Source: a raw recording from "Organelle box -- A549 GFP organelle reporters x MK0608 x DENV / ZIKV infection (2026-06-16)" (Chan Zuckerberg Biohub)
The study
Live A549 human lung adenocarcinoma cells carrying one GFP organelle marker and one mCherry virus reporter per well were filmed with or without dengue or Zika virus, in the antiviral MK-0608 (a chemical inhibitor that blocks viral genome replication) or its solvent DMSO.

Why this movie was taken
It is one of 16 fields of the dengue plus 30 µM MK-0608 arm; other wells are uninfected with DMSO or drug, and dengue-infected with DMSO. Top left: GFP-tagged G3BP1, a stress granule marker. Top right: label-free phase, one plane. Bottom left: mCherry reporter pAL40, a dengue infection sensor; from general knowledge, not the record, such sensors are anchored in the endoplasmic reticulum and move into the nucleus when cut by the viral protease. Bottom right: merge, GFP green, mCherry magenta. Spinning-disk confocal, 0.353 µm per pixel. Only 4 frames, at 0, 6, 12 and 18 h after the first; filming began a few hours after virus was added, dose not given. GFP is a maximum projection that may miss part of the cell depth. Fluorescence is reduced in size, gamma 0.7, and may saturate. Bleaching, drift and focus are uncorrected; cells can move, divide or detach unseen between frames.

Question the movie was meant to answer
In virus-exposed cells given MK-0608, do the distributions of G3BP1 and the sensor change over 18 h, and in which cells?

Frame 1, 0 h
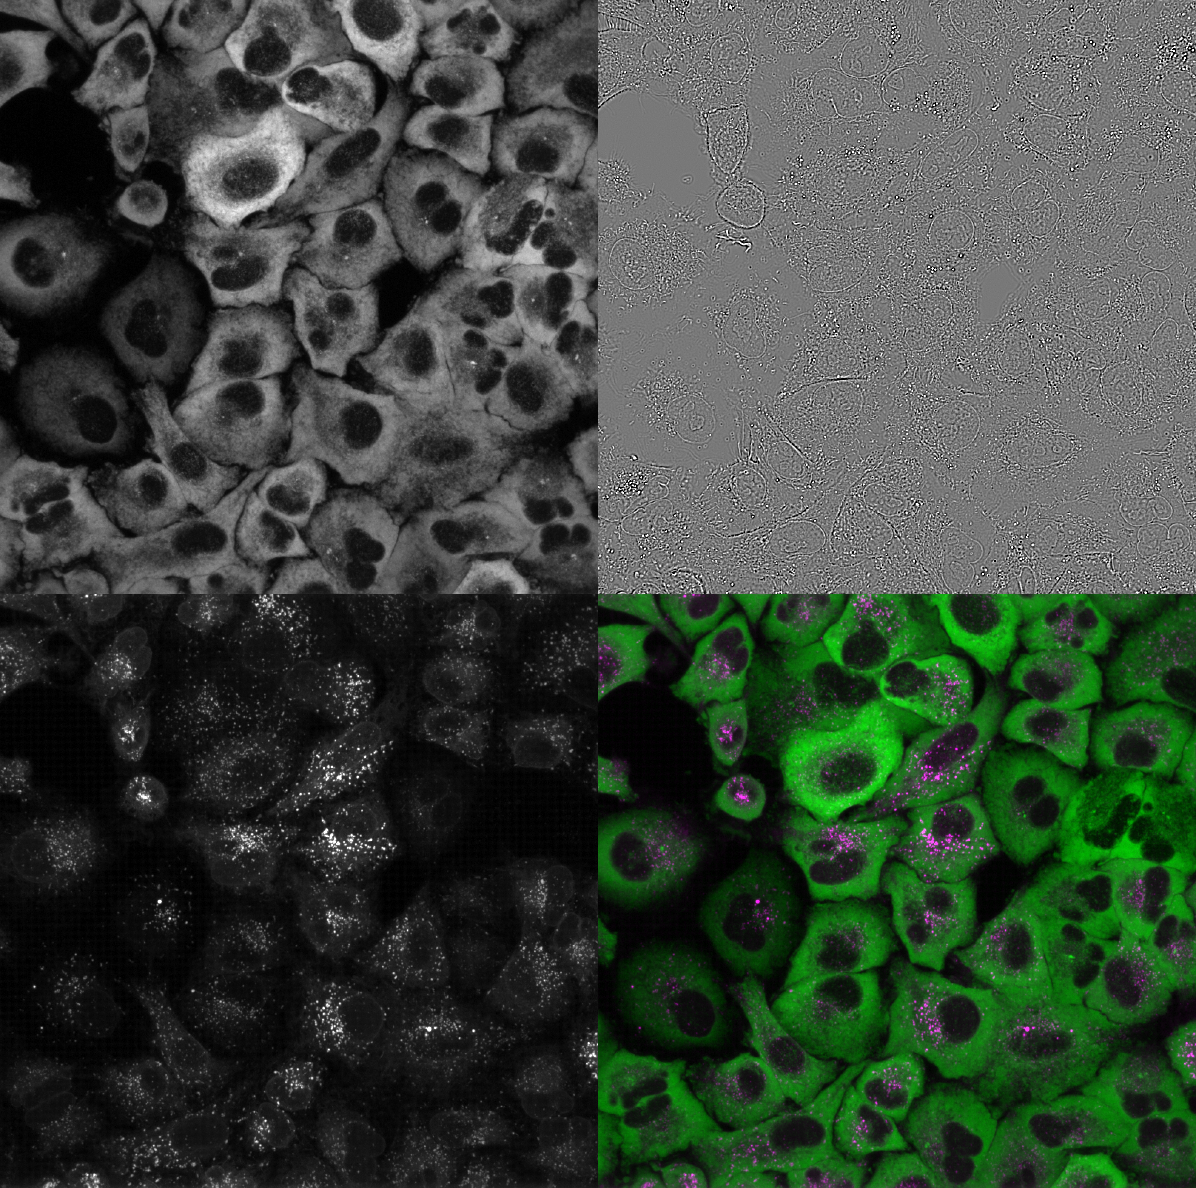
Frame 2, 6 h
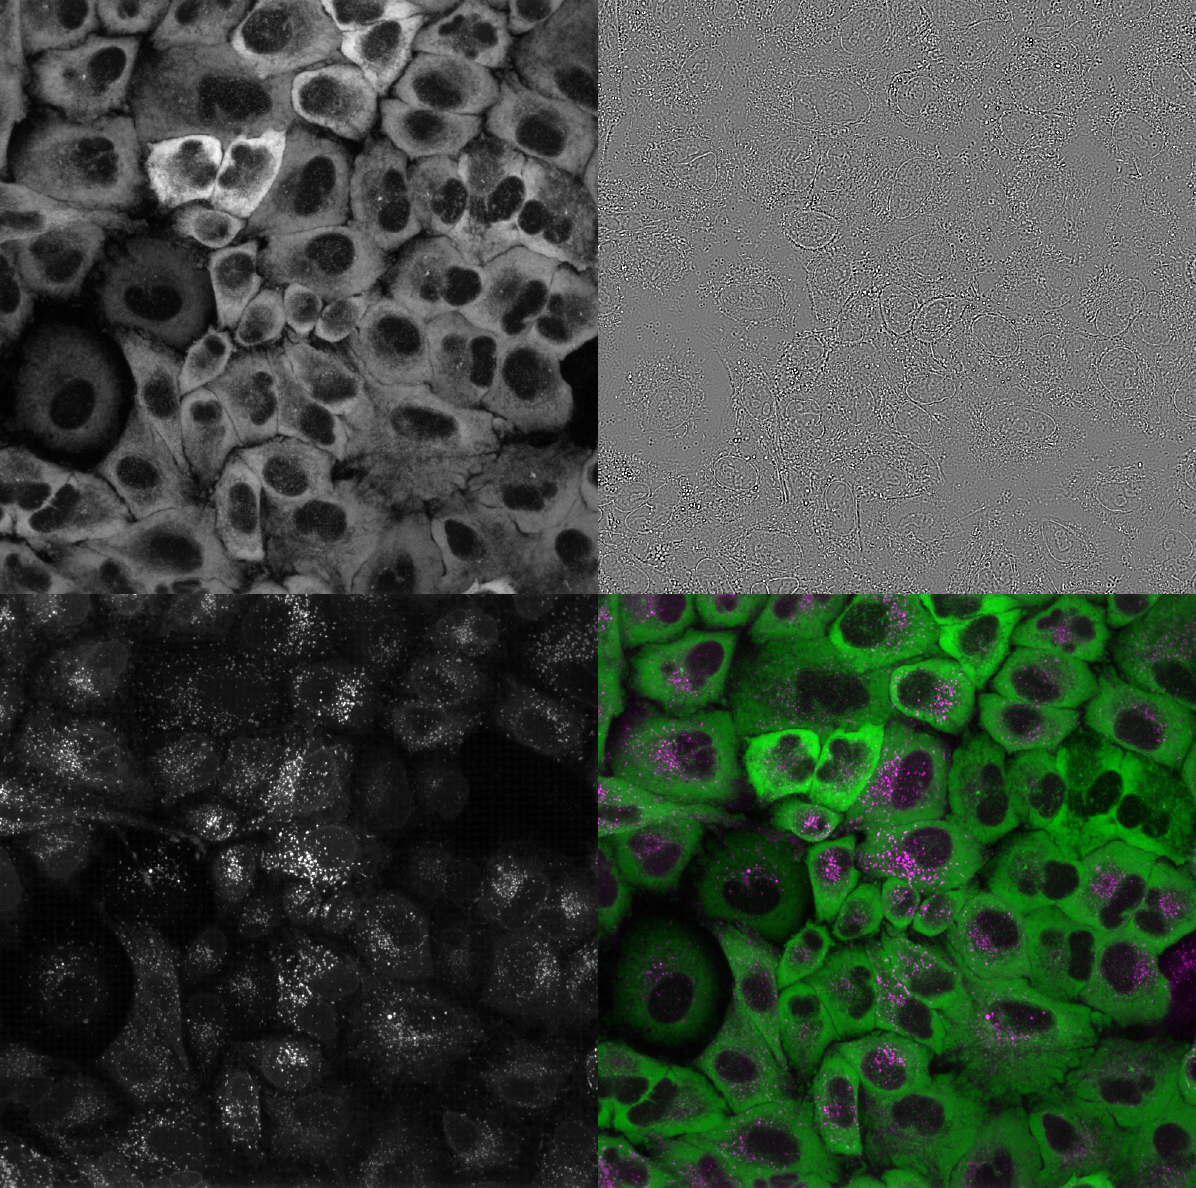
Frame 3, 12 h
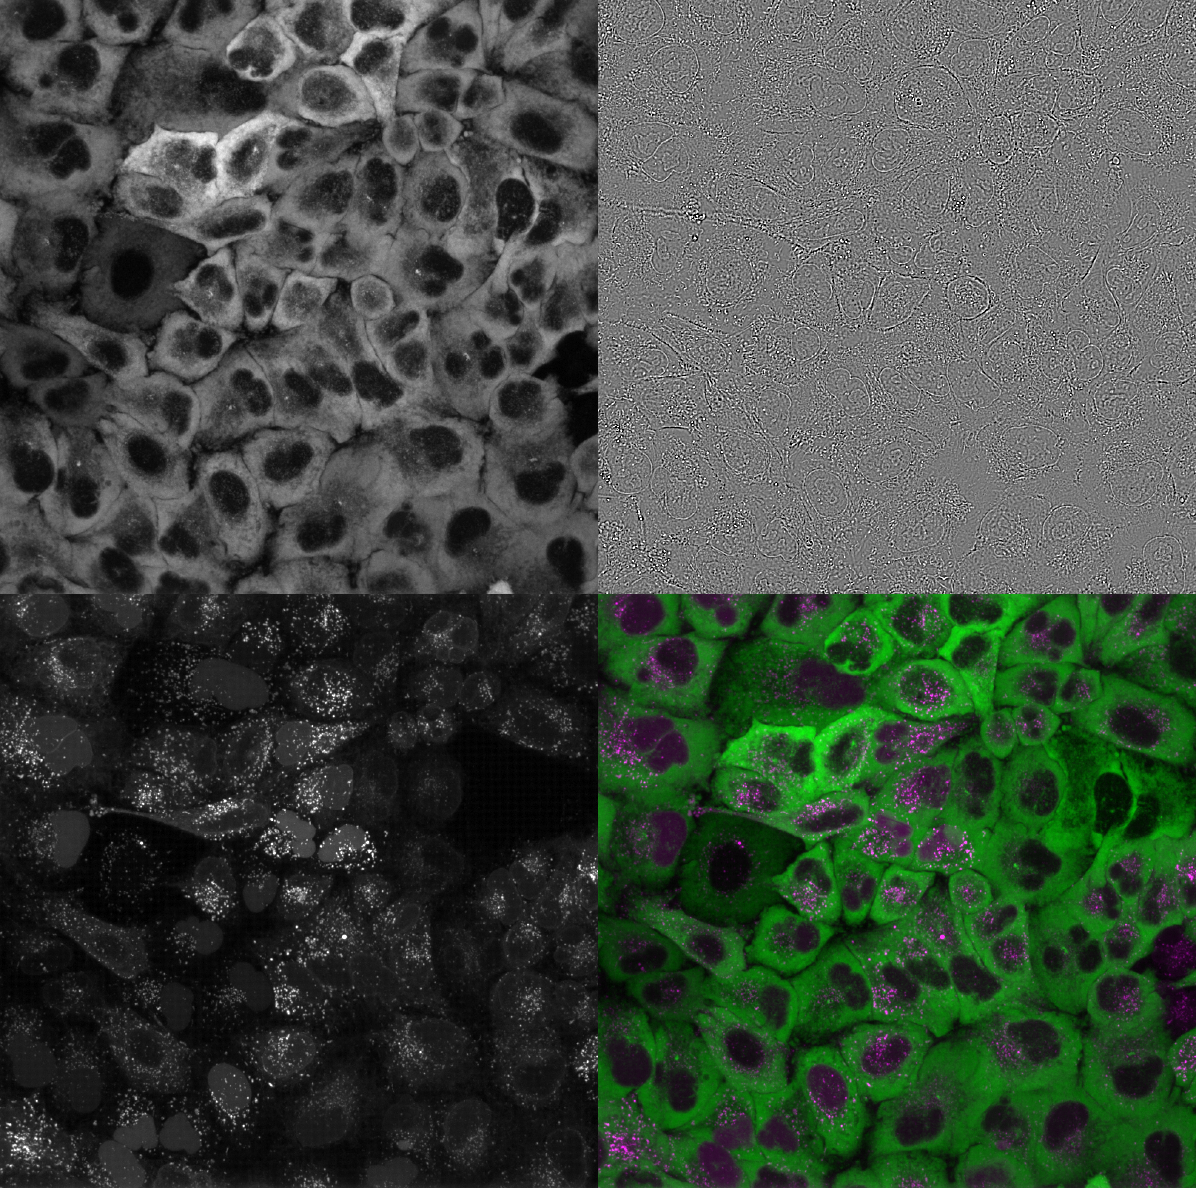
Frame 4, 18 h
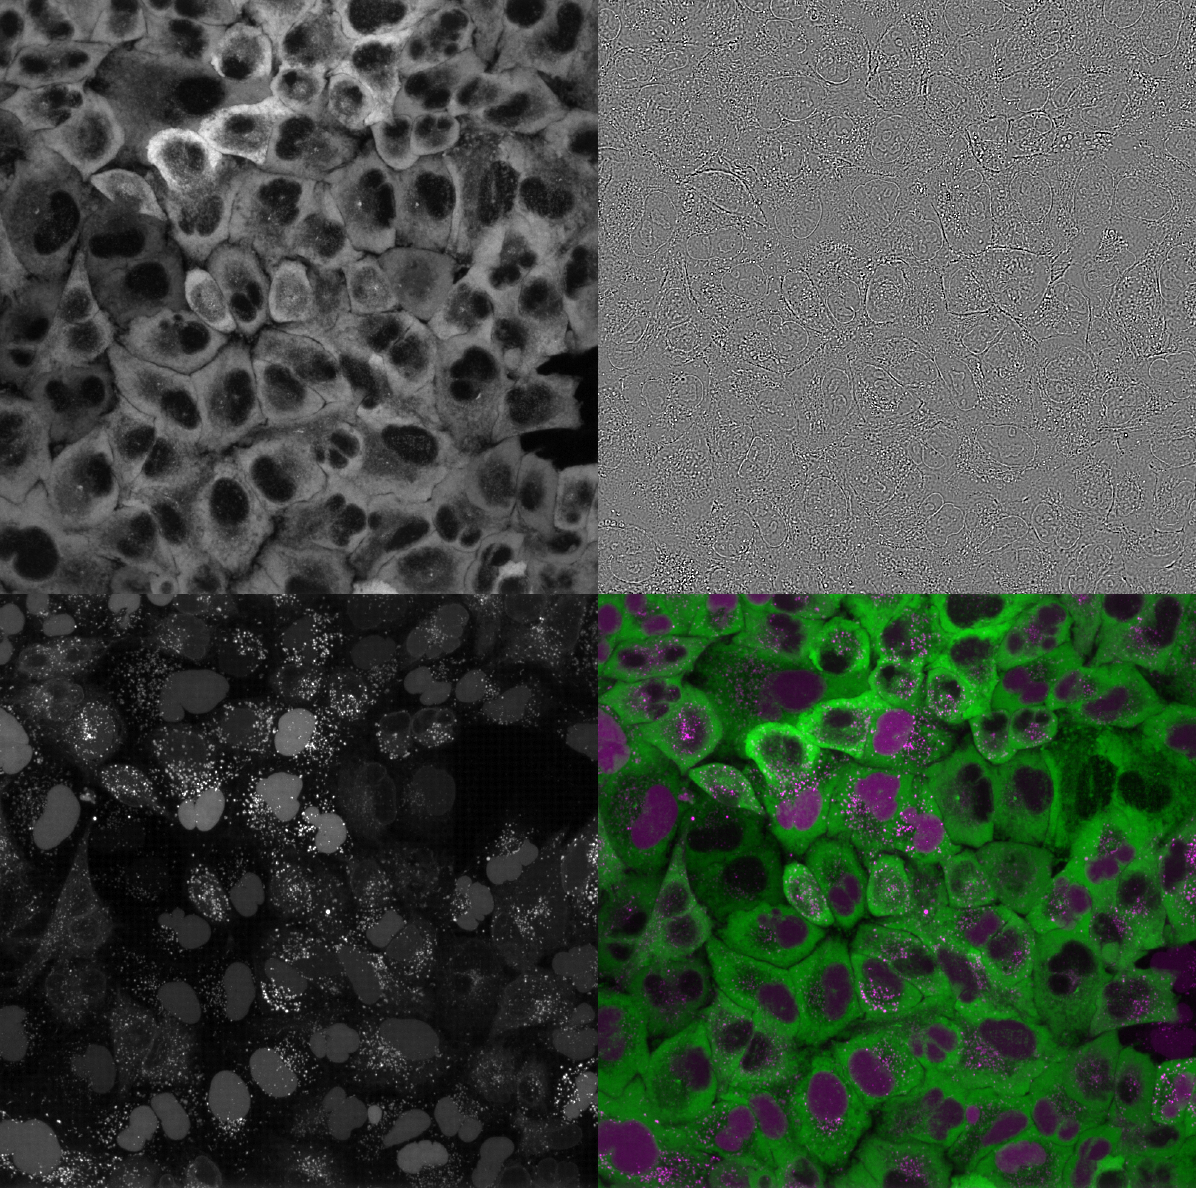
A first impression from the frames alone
Sensor cleavage under MK-0608 is stretched out in time, not simply delayed. The frames show no clear nuclear filling at 6 h, a filled subset at 12 h and about half of reporting nuclei at 18 h. With the counts in the notes, the drugged field at 12 h (20 of 68) matches the undrugged field at 6 h (11 of 39). In the next 6 h the undrugged field goes to 39 of 40, while this one reaches only 41 of 76. A pure 6 h time shift would have brought it near completion. The shape suggests more variable onset between cells, possibly from differences in incoming genome number, in conversion of the nucleoside to its active triphosphate, or from late entry or second-round infection. Which of these applies is inference. It is a single well per arm, and the second field of this well (43% then 77%) rises somewhat faster.

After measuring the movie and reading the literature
Antiviral spreads out when cells show dengue infection
In one well of dengue-exposed lung cells given the replication blocker MK-0608, the infection sensor filled the nucleus in 63% of 198 cells by the last frame, in a gradual and uneven rise, whereas in one untreated well it jumped from 22% to 92% of cells in six hours; why is not settled.

What could not be tested comes first: each arm is a single well, frames are 6 h apart, and no viral RNA, entry block or dose series exists. The shape of the curve is seen; its cause is not.

Dengue protease is thought to cut an ER-tethered red reporter, which then fills the nucleus. In the vehicle well few nuclei are filled at 6 h and nearly all at 12 h. With MK-0608 there is no rise at 6 h, some filling at 12 h, and a mixture of empty, half-filled and full nuclei at 18 h. An uninfected drugged field does not progress.

Nuclei were segmented from G3BP1, independently of the sensor. Over three drugged fields, 48/178 cells were filled at 12 h and 125/198 at 18 h. Over two vehicle fields, 17/78 were filled at 6 h and 82/89 at 12 h. Drugged cells at 12 h thus resemble vehicle cells at 6 h but do not make the same jump. This holds for every threshold and gate tried, so the observation is confirmed and a rigid shift is a poor description.

The interpretation is less secure. A time-stretch of 1.6-2, an added spread in onset, and a 5 h shift with about a third of cells not filling all fit the counts similarly. Cell matching favours slower progress: of cells that started at intermediate ratio and advanced, 25/44 drugged and 24/24 vehicle cells became strongly filled. Against this, clearly started cells alone show no significant difference (11/19 against 8/10, p=0.41), and the gain in nuclear signal differs only slightly (p=0.05); the contrast lies mostly in perinuclear signal that has not emptied. Slowing within cells is my best explanation, at about 50%. The first reader's more variable onset is possible but not required.

Could the imaging produce it? The record says only that GFP is a maximum projection; how the sensor plane was made is not stated. Projection, crowding and overlap can raise perinuclear signal and so inflate half-filled counts, most in D3_11. They would not easily turn 92% into 63%, since an absolute difference measure and the sparser D3_6 agree. Display contrast is fixed across movies.

The nearest opened paper describes a similar dengue sensor with average half-maximum near 14 h, without a replication inhibitor in the passages read; the nucleoside was studied in bulk against Zika. What remains new is the per-cell spread under this drug, in one well. Less synchronous infection under partial inhibition is expected, so I score it modestly.

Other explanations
1. Shift of about 5 h plus a subset that does not fill within the movie (plateau about 0.63): equal or best fit to the counts (-logL 377.8). Alone it would not give 56/125 partly filled nuclei, but that measure is sensitive to perinuclear background. 20%, and may coexist with slowing.
2. Drug adds cell-to-cell variation (for instance nucleoside activation): fits (378.8), not required. 12%.
3. Well-to-well difference in virus dose, density or sensor level: not excluded for the size or shape, one well per arm. 10%.
4. Late entry or second-round infection in the drugged arm: untested; neighbour correlation is weak (0.21-0.29 in five field-times, p 0.018-0.076; -0.01 in D3_6 at 18 h, p=0.45) and sister cells would give the same. 5%.
5. Imaging artefact: see full report. 3%.
A rigid 6 h shift with full response is rejected as a description of these wells.

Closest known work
Nearest opened: PMC9640912 (passages), FlavER, an ER-anchored dengue-protease reporter filmed in U2OS cells. Same: sensor principle, live dengue kinetics; translocation from about 8 h, half-maximum about 14 h on average. Differs: other cells and construct, no replication inhibitor in the passages read. Left as new: the spread of filling under MK-0608.
PMC4862633 (passages): 7DMA, the same compound from general knowledge, against Zika. It acts at onset of RNA synthesis and delays disease in mice. Differs: bulk assays, Zika.
PMC7600424 (passages): coxsackievirus protease sensors with the inhibitor 2APB, which left translocation kinetics unchanged. Differs: virus, drug, result.
PMC10901367, PMC5671993 (not opened, abstracts): cell-to-cell differences in herpesvirus gene-expression onset. Differ: virus, no polymerase inhibitor in the abstract text shown.

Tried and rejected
First segmentation missed many nuclei; the next returned nothing; replaced. Rigid shift rejected. Threshold and gate artefacts rejected. Filling by drug alone rejected. Matched cells starting below 1.5 (drug 10/40, vehicle 12/15 pass ratio 3) are no longer used as evidence for slowing, since non-responders or a lower hidden viral level would give the same. Neighbour correlation was weak; nuclear area correlated with filling at 18 h in two of three drugged fields (rho 0.39, 0.33), unexplained and not pursued. Searches for per-cell antiviral kinetics found nothing closer.

